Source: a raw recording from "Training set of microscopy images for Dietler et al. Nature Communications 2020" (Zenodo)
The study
The authors gathered phase-contrast images of live budding yeast (Saccharomyces cerevisiae, W303 background) to train YeaZ, a neural network that segments yeast cells. The collection as a whole includes normally growing cells, cell-cycle-arrested mutants and DNA-damaged cells, in synthetic complete medium with glucose, galactose or raffinose.

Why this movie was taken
It is one of many training recordings, not a test of one treatment, and there are no designated controls. Its genotype, sugar, treatment and any stimulus times are not recorded. Other crops with the same source name are inferred to come from the same field of view. There is one panel and one greyscale channel, phase contrast, with no fluorescent marker; bright rims around cells are phase halos. Per the general methods, cells grew in a CellASIC microfluidic chip and were imaged at 60x with an Orca-Flash4.0 camera. The movie has 30 frames in stored order, inferred to be time order; frame interval, its regularity, and real start and end times are unknown. The field is 520 x 570 pixels, about 0.108 µm per pixel (inferred), cropped by the authors. Contrast is fixed throughout; frames were not registered or resized.
Question the movie can be used to answer: how do the number, size, shape, internal appearance and arrangement of the cells behave over the recording, if they change at all?

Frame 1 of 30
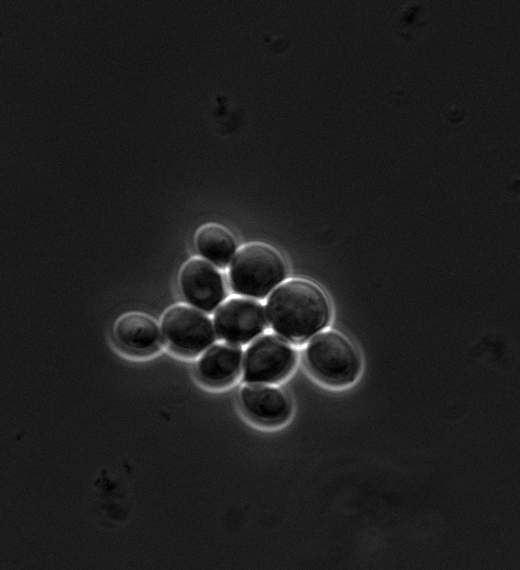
This is a small colony of budding yeast, about eleven cells pressed into a single layer in a microfluidic chip that normally supplies fresh medium. Each cell is a walled, turgid ovoid. In a cycling yeast, passing Start in late G1 commits the cell to polarise actin and secretion to one cortical site. A bud grows there, receives a nucleus through the neck, and is cut off by a septum, while the mother itself enlarges only slowly. Daughters often stay beside their mothers, so a cluster like this probably descends from one or a few founders.

The cells look intact: their interiors are dense and phase-dark, with no pale, collapsed ghosts. Paler round compartments in several, clearest in the central cell and its upper-left neighbour, are most likely vacuoles, which are less refractile than the protein-rich cytoplasm. Diameters run from roughly 4.5 to nearly 7 µm. The largest, rounder cell, with granules near its edge, could be an older mother or one that kept growing without dividing.

No small bud is evident, but touching pairs could be large-budded cells or separated neighbours, since phase contrast does not show whether the neck is closed. Genotype and sugar are unknown, so later frames must show whether these cells bud, merely enlarge, or stay arrested.

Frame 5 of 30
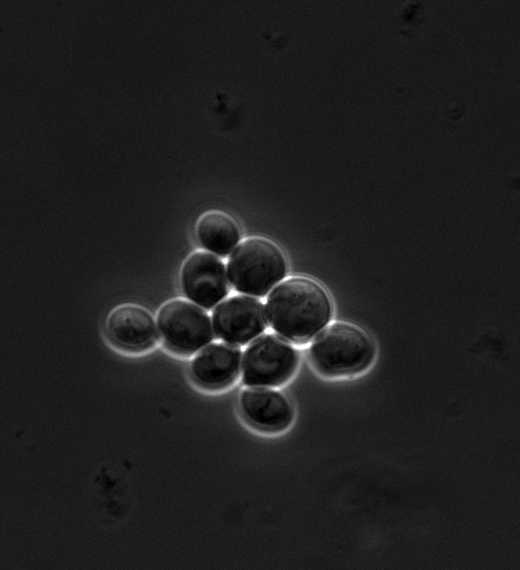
The colony is growing by enlarging its existing cells, with no new ones added: all eleven remain and none shows a clear bud. Continued wall extension under turgor, with synthesis filling the added volume, probably explains why several cells, including the far-left and upper-left ones, are modestly larger. As they swell they press together. The gap between the upper-left cell and its neighbour narrows to a tight contact, and the small top cell is carried outward. Growth without budding fits G1 cells that have not passed Start, an arrest, or large-budded pairs whose growth has not yet led to a new cycle; the unknown frame interval leaves these open.

The outer cell beside the largest one pivots abruptly between frames 3 and 4, so crowding or flow probably overcame its weak hold, though mother–daughter separation is possible.

Pale vacuole-like compartments change outline, becoming crescent-shaped in the upper-left cell. This suggests moving or remodelling vacuoles, although focus shifts could contribute. No cell shows signs of lysis.

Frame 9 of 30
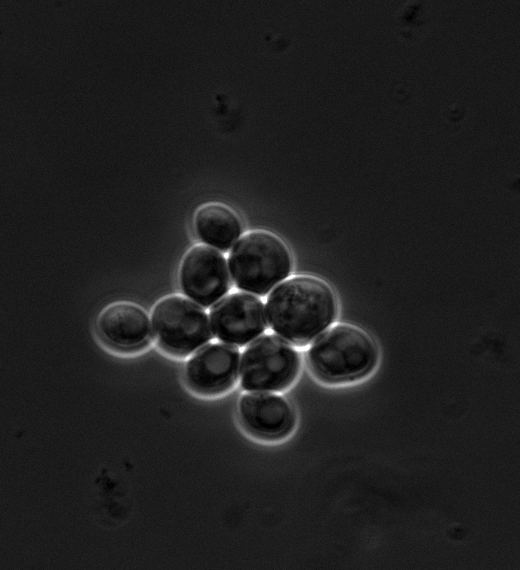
The colony is still adding volume without adding cells: all eleven remain, with no new bud, while the far-left, left, largest and right-hand cells swell a little. Their expansion is slow and steady, and pushes the top, bottom and far-left cells outward while the packing order holds. Persistent growth without budding makes a prolonged G1 or a cell-cycle arrest somewhat more likely, though large-budded pairs and an unknown frame interval still prevent a firm call.

Inside, vacuoles are probably enlarging and rearranging. The lower-left cell's pale compartment becomes a distinct disc, one rounds up in the bottom cell, and several lobes appear in the right-hand cell. The central cell shows separate pale lobes by frames 7–8, then a curved compartment, which could reflect vacuole fusion or merely rotation. In other yeast work, vacuole volume scales with cell size, so growth may drive this; clearer outlines in many cells could also partly reflect focus. The largest cell instead stays mottled, perhaps with small vacuoles or granules.

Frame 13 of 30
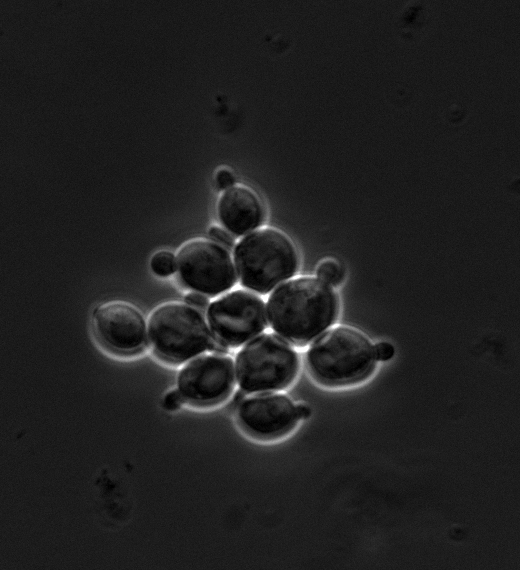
The colony has passed Start almost in unison. After nine frames of growth without budding, local tips appear on the top and right-hand cells by frame 10. By frame 13, six outer cells (top, upper-left, largest, right-hand, lower-left and bottom) carry distinct buds, up to about 2–2.5 µm across. Growth has probably switched from general wall expansion to Cdc42- and actin-directed secretion at one site per cell. The far-left cell's pointed outer end may be another starting bud, and small bodies squeezed into crevices around the upper-left, left and central cells are probably buds too, with uncertain parents.

Such synchrony among cells of different sizes suggests a common cue, such as release from an arrest or a medium change, rather than independent size control. The earlier lack of budding was therefore temporary, and budding cells once possibly paired now behave as separate cell-cycle units. Buds growing in the crevices probably wedge neighbours apart, and may have helped pivot the upper-left cell between frames 11 and 12.

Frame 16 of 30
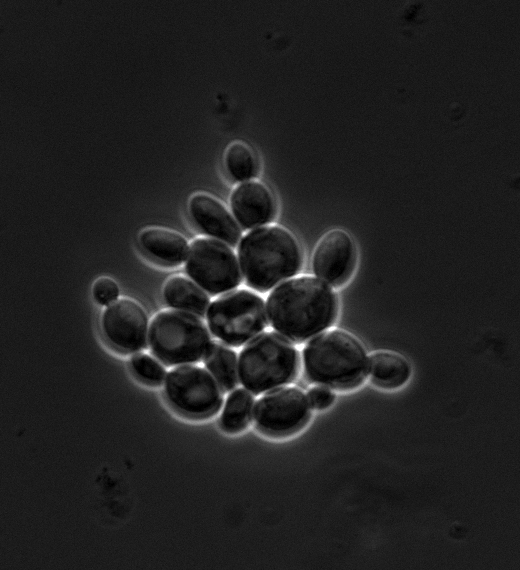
The colony is now directing most of its visible growth into buds. The largest cell's bud goes from a small sphere to an ovoid about 6 µm long in three frames, and the upper-left, top and right-hand buds also elongate, while their mothers change little in size. This fits polarised secretion supplying membrane and wall to the bud. The elongated shapes suggest sustained apical growth, although large mothers could also simply support rapid budding.

The far-left tip was indeed a bud, and it is now a distinct sphere. The four crevice bodies also enlarge, giving eleven buds for eleven original cells. That suggests one per cell. A dark neck seems to join one crevice bud to the left cell, but the others' necks are hidden and their parentage uncertain. The far-left bud separates from its pointed tip only in frame 14, so entry was synchronous only within a few frames. The bottom cell's bud emerged with the others but grows more slowly, so timing and growth rate both vary.

Expanding buds probably wedge the lower-left cell outward and turn it, bringing its bud against the far-left cell. The left cell's vacuole becomes a clear disc, whereas the central cell's curved compartment resolves into several lobes, perhaps by fission or rotation. No separation is evident.

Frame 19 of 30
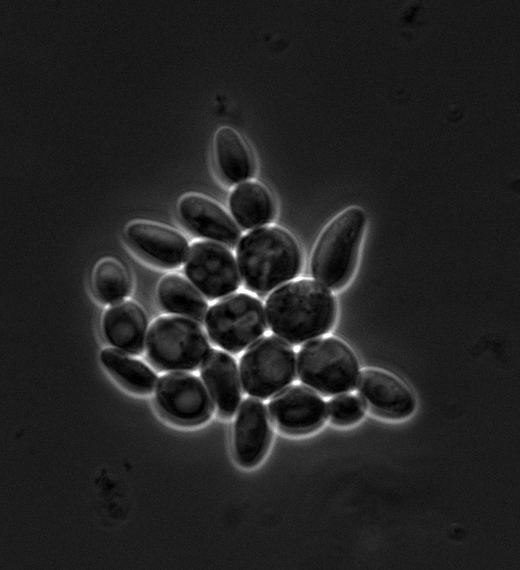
The colony is still pouring growth into its buds, and their shape now points to unusually prolonged apical growth. The largest cell's bud lengthens from about 6 µm in frame 16 to about 9 µm, longer than its mother, and keeps a tapered tip, while others become narrow ovoids. In other yeast work, progression through mitosis redirects secretion from the tip to the whole bud and rounds it, with G1 and mitotic cyclins pushing this switch in opposite directions [PMC2714844]. The switch is therefore probably delayed, perhaps by a G2/M delay, during which polar growth continues [PMC2291192], or by persistent G1 cyclin activity. The shape alone does not show which. The late far-left bud stays rounder. Mothers hardly enlarge.

The count holds at eleven mothers and eleven buds, with no second buds or clear separation. Elongation of the crevice bud beside the bottom cell swings it outward by frame 17, while the right-hand bud turns against the bottom cell's small bud.

Vacuoles are remodelling: the upper-left cell's disc becomes several small ones, whereas lobes in the cell above the bottom cell give way to one disc. Fission and fusion are likely, although focus or rotation may contribute. Pale areas in some buds could be inherited vacuoles.

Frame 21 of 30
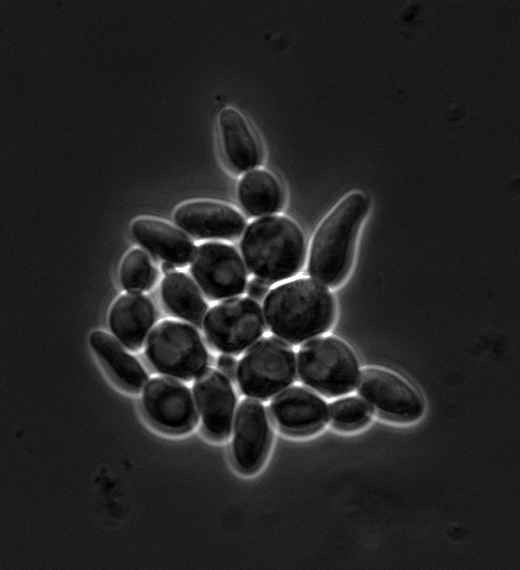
The colony seems to have started a second round of budding at three or more sites, while most first buds are still attached or pressed against their mothers. A faint body appears in frame 20 where the central, upper and largest cells meet. By frame 21 it is distinct, about 2 µm across; a similar one sits between the left and central cells, and a smaller one, about 1 µm, lies between the upper-left cell's bud and the tip of the crevice bud below it. Necks are hidden, so parentage is uncertain, and the smallest could belong to a first-round daughter. Either mitosis finished and cells re-entered G1 without separating, or the budding oscillator fired again without division, as in yeast lacking mitotic cyclins.

First buds remain strongly apical. The largest cell's bud reaches about 10.5 µm and bends, and the top bud also lengthens, which supports delayed isotropic growth.

The left flank rearranges abruptly after frame 20: the far-left pair moves inward and the upper buds swing flatter, probably as growing buds relieve crowding. The upper-left cell's vacuole lobes give way to one disc, consistent with fusion.

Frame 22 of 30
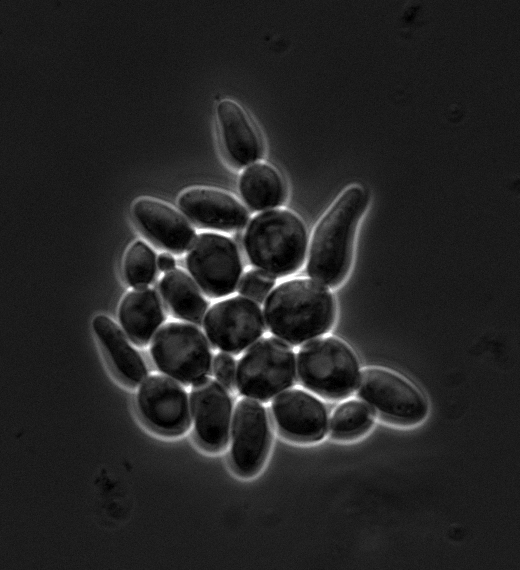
The colony's growth is shifting into the second round of buds. The body between the central, upper and largest cells expands from about 2 to 3.5 µm in one frame and takes on the angular shape of its crevice. The one between the left and central cells lengthens to nearly 4 µm, while the body beside the upper-left cell's bud becomes a distinct sphere. Such rapid, localised enlargement supports these being true buds, with secretion repolarised to new sites. The outer end of the far-left cell's bud also becomes pointed, which could be another site starting. A small dark body where the left cell meets the crevice bud below it has been there since that bud was small, so it is more likely the neck region, which makes the left cell the probable parent. The first buds lengthen only slightly and none visibly separates, so completed mitosis and rebudding without division both remain possible.

The trapped buds probably act as wedges: the upper and upper-left cells move outward and part, while the far-left pair shifts further inward. The right-hand cell's paired vacuole lobes give way to one larger disc and a smaller one, whereas the disc in the cell above the bottom cell becomes several lobes; remodelling is likely, though focus may contribute.

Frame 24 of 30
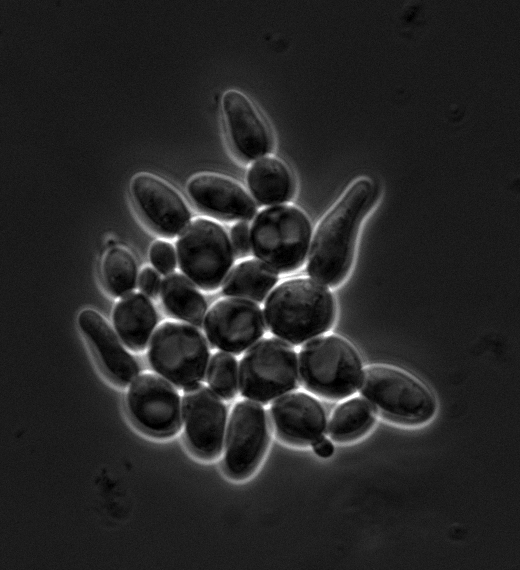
The second round of budding is spreading through the colony, and one new bud now has a fairly clear parent. A nub on the exposed edge of the bottom cell, present by frame 23, is a necked sphere about 2 µm across by frame 24. It lies beside that cell's first bud, which is still in contact, so the mother probably repolarised near its previous bud site. Whether mitosis and septation came first remains hidden.

Two more bodies have appeared, between the upper and upper-left cells and beside the far-left cell's bud. A faint, out-of-focus ring also forms at the pointed outer tip of the far-left cell's bud by frame 23, and may be a bud starting on a first-round daughter. The sphere near the upper-left cell, now about 3 µm, tapers toward the tip of the first bud wedged below it, so that daughter may be its parent too. The central crevice bud reaches nearly 6 µm, while first buds enlarge only slightly. Expanding buds probably push the upper and far-left cells outward.

Vacuoles keep remodelling: the left cell's disc gives way to paired lobes and the upper cell shows distinct lobes, though focus may contribute.

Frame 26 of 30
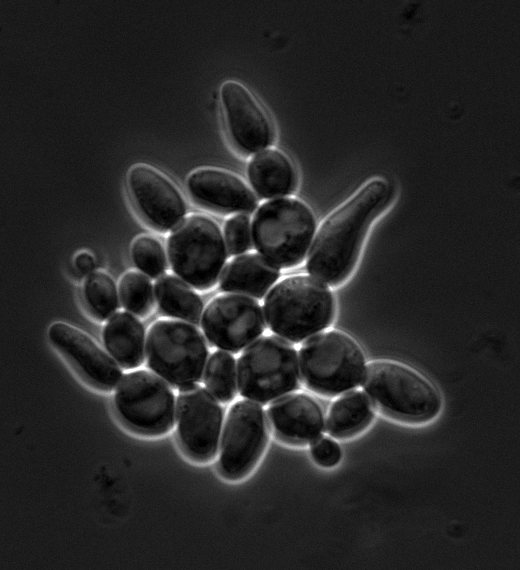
A first-round daughter now more clearly carries a bud of its own, taking growth beyond the original mothers. The faint ring at the outer tip of the far-left cell's bud becomes a sphere about 2 µm across by frame 26. It remains slightly out of focus, so its neck is unresolved. If it is a true bud, the daughter has its own polarity site and probably its own nucleus, which favours completed mitosis over mothers merely rebudding, though it is not proof.

The other second-round buds keep enlarging. The bottom cell's goes from about 2 to 3.4 µm, and the body near the upper-left cell and the one beside the far-left bud also swell clearly. Their expansion probably drives the far-left pair outward and swings the lower-left cell's long bud away. The largest cell's bud still lengthens slowly, to about 13 µm.

The left cell's vacuole lobes give way to one compartment, then lobes again, so these outlines show rapid remodelling, rotation or focus, with no net trend.

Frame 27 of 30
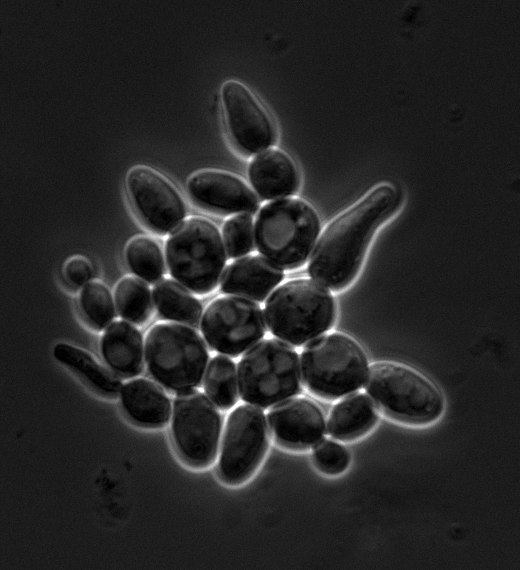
The lower-left cell has abruptly lost volume, most likely through turgor collapse and death. Between frames 26 and 27 the mother shrinks from about 7 to just over 5 µm across, and its long bud thins and shortens too. The mother's pale vacuole disappears and its contents turn uniformly dark, consistent with water loss, vacuole rupture and recoil of a wall previously stretched by turgor. The cell remains dense rather than becoming a pale ghost, so it has not visibly emptied.

The simultaneous collapse of mother and bud suggests an open neck and shared cytoplasm, meaning this pair had probably not finished cytokinesis. Neighbours keep their size, which argues against osmotic shock from the medium; the cause could be a wall or membrane failure.

Elsewhere growth continues: the far-left daughter's bud reaches about 3 µm, strengthening its identification as a bud, and the bottom cell's second bud also enlarges. The far-left pair shifts toward the collapsed cell, probably filling the space it gave up.

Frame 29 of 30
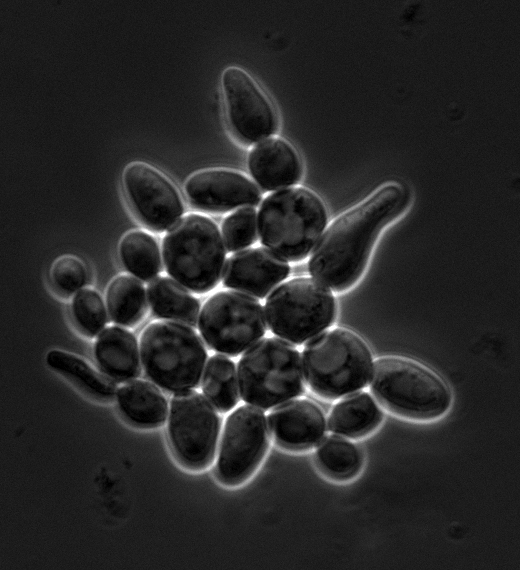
The colony keeps investing in its youngest buds, while the collapsed lower-left pair shows no recovery. Its mother and thin bud stay small, dense and dark and are merely nudged outward, with no sign of regained turgor or further emptying. This supports death, or at least lasting arrest of growth, over a brief water loss.

The living cells are unaffected. The bottom cell's second bud swells into an ovoid almost 5 µm long, and the far-left daughter's bud enlarges to roughly 3.5–4 µm. Older first buds change little, and no new bud or clear separation appears. Combined expansion of the crevice buds probably pushes the upper and top cells and the far-left group outward, opening a gap beside the largest cell's bud.

The upper cell's single large vacuole becomes bilobed, then multilobed, while the central and left cells also show smaller compartments. Vacuole fission is plausible, since in other yeast it accompanies inheritance into buds or hyperosmotic stress, but no general shrinkage supports the latter, and rotation or focus may contribute.

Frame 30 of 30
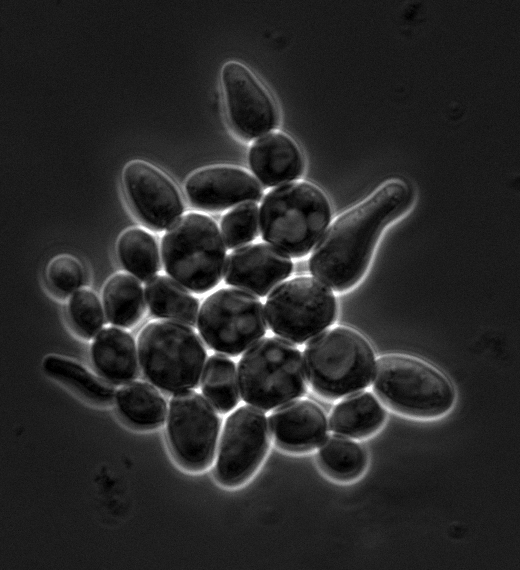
The colony ends still growing slowly, with no new bud and no visible separation. The outer cells and buds shift slightly outward, including the top pair and the far-left group, probably pushed by the combined small expansions of crowded cells. The collapsed lower-left pair stays small and dark, which further supports lasting loss of function. About 29 bodies are present, matching eleven originals, eleven first buds and seven later ones.

Vacuoles change most. The upper cell's compartments become a large clustered group with smaller lobes, the far-left cell's oval becomes two lobes, and the right-hand cell's two compartments give way to one large one. These opposite changes weaken the idea of colony-wide fission and fit continual fusion, fission or rotation, with some focus effect.

Over the recording, growth without budding gave way to near-synchronous, strongly apical budding, then rebudding. Phase contrast leaves both the initial delay's cause and completion of division unresolved.

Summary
Budding yeast grow by turgor-driven wall expansion; after Start, polarised secretion directs that growth into a bud. Real times are unknown, so frames serve as the clock. In frames 1–9, eleven crowded cells enlarged without budding, and the colony's projected area rose by about a quarter. Tips appeared by frame 10, and by frame 16 there were eleven buds, probably one per mother, so the colony passed Start almost in unison. From then to about frame 21 visible growth went mainly into these buds. Most became elongated, which suggests prolonged apical growth before the switch to growth all around the bud. New buds appeared from frames 20–21. A faint ring at the tip of one first-round daughter in frame 23 grew by frame 26 into a probable bud of its own, favouring at least some completed mitoses. Expanding buds probably wedged neighbours apart and reshaped the cluster. Vacuoles appeared larger and more distinct, then kept changing outline. Between frames 26 and 27 one mother and its bud collapsed together and did not recover, while the other cells continued to grow until frame 30.

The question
The movie answers this clearly for number, size, shape and arrangement, and partly for internal appearance. Bodies rise from eleven (frame 1) to about 29 (frame 30): eleven originals, eleven first buds and seven later ones. This counts bodies, not completed divisions, because necks are mostly unresolved. The colony's projected area grows about 3.5-fold. Many original cells enlarge, especially before budding, whereas the collapsed mother loses about a third of its projected area (frames 26–27). Buds change from spheres (frame 13) to long ovoids (frame 21), and trapped buds become angular (frame 26). The cluster stays essentially one layer, spreading outward and reordering at its edge. Vacuole-like compartments change repeatedly, but focus and rotation limit interpretation. The causes cannot be determined.

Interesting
First, cells of different sizes budded almost together after a delay. In a neighbouring crop, inferred to be from the same field, new buds also first appear at about frames 13–14, which supports a shared cue. This could mean release from a G1 block or a nutrient change. I am confident of the synchrony, not its cause. Whi5 and septin reporters, with logged medium changes, would test it.

Second, the largest cell's bud reached nearly 14 µm; its base widened from about 4 to 5.5 µm (frames 19–30) while its tip stayed narrow. Apical growth may have given way slowly to lateral growth, through persistent G1 cyclin, delayed mitotic Cdk activity, a morphogenesis checkpoint or a filamentous programme. I am confident of the shape and unsure of the mechanism. Nuclear, septin and polarity markers would follow the switch, and deleting SWE1 would test the checkpoint.

Third, a mother and bud collapsed within one frame interval while neighbours kept their size. Shared cytoplasm and a local wall or membrane failure could explain this. In the neighbouring crop two cells also fail abruptly, in frames 1–2 and 4–5, one shrinking and one turning pale, so such losses are scattered in time rather than one common shock. I am fairly sure of turgor loss, less sure of death or an open neck. Propidium iodide would test membrane integrity; photobleaching cytoplasmic GFP in similar pairs before collapse would test continuity.

